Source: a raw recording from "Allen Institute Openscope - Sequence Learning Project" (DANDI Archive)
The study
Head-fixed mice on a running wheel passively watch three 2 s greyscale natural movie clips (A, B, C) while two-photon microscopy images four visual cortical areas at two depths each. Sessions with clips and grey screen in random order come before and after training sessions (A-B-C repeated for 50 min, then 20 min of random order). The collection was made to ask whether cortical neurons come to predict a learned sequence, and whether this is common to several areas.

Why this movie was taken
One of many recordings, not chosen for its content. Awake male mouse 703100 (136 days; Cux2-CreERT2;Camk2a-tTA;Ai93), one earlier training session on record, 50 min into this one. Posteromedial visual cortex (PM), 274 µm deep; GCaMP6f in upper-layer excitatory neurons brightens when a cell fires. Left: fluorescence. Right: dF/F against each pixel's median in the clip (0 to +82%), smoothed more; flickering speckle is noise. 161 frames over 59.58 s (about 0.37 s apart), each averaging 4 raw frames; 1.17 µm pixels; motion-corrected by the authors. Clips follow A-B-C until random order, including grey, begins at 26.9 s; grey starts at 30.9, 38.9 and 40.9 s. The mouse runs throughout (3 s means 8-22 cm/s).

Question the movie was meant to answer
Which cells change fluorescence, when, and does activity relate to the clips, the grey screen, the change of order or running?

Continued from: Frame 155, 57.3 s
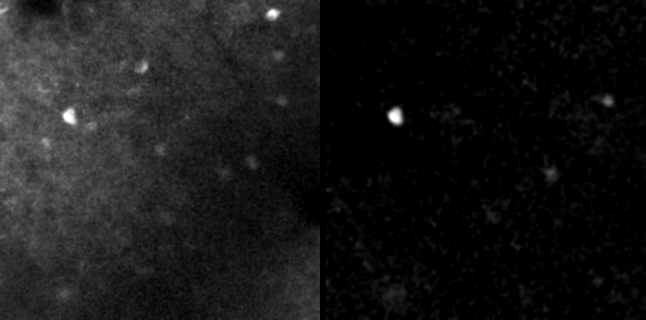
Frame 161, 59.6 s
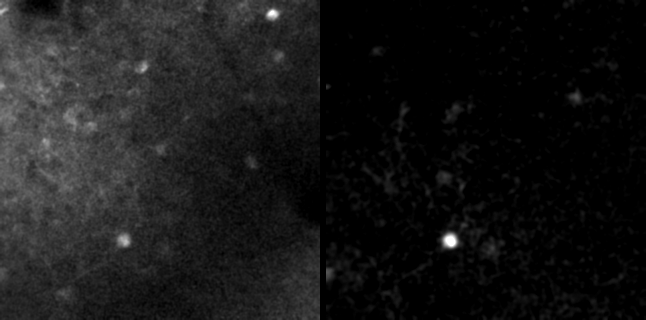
PM ends the recording as it ran for most of the minute, with one neuron falling silent while another begins a strong burst. The upper-left neuron stops firing and clears its somatic calcium over about 1.5 s, nearly reaching baseline by 58.8 s; its smooth decline fits buffering and extrusion. The mouse is still running but more slowly (mean 10 cm/s). Two lower-left cells, one blurred, rise weakly at 57.7 s and then fade.

A lower-middle soma is faintly raised at 58.8 s, strong by 59.2 s and beyond the display range at 59.6 s. Its onset straddles the change to clip B at 58.9 s, so onset drive is possible but unproven; it also fired in grey at 39.5 s, so B is not its only drive.

Fine processes below the upper-left soma light at 58.5-58.8 s, mostly before this burst, and are much fainter by 59.2 s. They are therefore unlikely to be its back-propagated signal and probably belong to other cells. The diffuse glow beside the soma peaks with them, suggesting shared neuropil activity or an out-of-focus neighbour, perhaps their source.

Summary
Excitatory neurons of PM fire sparsely here. Spikes let calcium in, GCaMP6f reports it, and buffering and pumps then clear it, usually from thin processes before somata. Most cells stay near baseline while a few at a time burst and give way to others. An upper-middle neuron fires the most extensive burst, filling its arbor at 9.7 s and again at 11.5 s, and returns at 37.6 s. After the order breaks at 26.9 s several cells brighten together at 29.4 s. Larger field-wide rises, probably neuropil, follow: about 10% just after grey begins (31.3-32.4 s), 12% around the next grey (38.7-39.5 s, starting before it) and 15% at 45.8 s in clip B. Individual neurons also switch on in grey at 32.0 and 39.5 s. A large upper-left neuron fires at 46.2 s and fills its arbor at 56.2 s, and a lower-middle soma is bright at 59.6 s. Near-silences at 4.8, 22.3 and 36.1 s occur despite running. Steadily bright somata hold their level, so large movement in depth is unlikely; small shifts may still alter thin processes.

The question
Partly. Which cells change and when is clear, and some activity relates to the clips. Activity patterns are more alike between presentations of the same clip than of different clips, a small difference unlikely from shuffled labels. The clearest case is a small lower-right neuron, which fires about 1.5 s into each ordered B (6.3, 12.3, 18.2, 24.4 s, two of them weakly) but in none of the three complete random-order B clips. The large upper-left neuron fires 1.3 s into two of the random-order Bs (46.2, 56.2 s). The upper-middle neuron responds early in only two of nine A clips. Beside the brightest soma, three different neurons are active; one, nearly silent in the ordered part, fires around seven stimulus changes after 31 s, once possibly before the change, but skips others. Grey does not silence PM. The order change brings no immediate surge. Running does not sustain firing: fewer sites are active in faster 3 s periods (rank correlation about -0.6, one minute only). In other recordings, faster running also often goes with lower activity in PM (PMC8967903). Stationary periods are missing.

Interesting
1. The lower-right neuron follows B in the ordered sequence and then ignores it. It could depend on the learned order, adapt, or change with state. Confidence is high for the timing, low for the cause, because it is one cell picked out from many. Many ordered and random presentations, with B both after A and after other clips, would test it.

2. A beaded process and a hairpin brighten together in two grey periods (32.4 and 41.3 s) and not clearly in any clip before the first. They could be one axon, perhaps with long-range or feedback-related output, or separate processes sharing drive. Confidence is low, because only three grey periods were shown and small focus shifts are possible. Volumetric imaging with single-cell labelling and many grey trials would test it.

3. Large bursts repeatedly fill dendrites (9.7, 11.5, 37.6, 56.2 s), which then dim before the soma. Back-propagation with faster clearance in thin branches is likely, and local dendritic spikes could add. Confidence is fairly high for the order of clearance, low for dendritic spikes. Faster dendritic imaging with somatic recording would separate them.

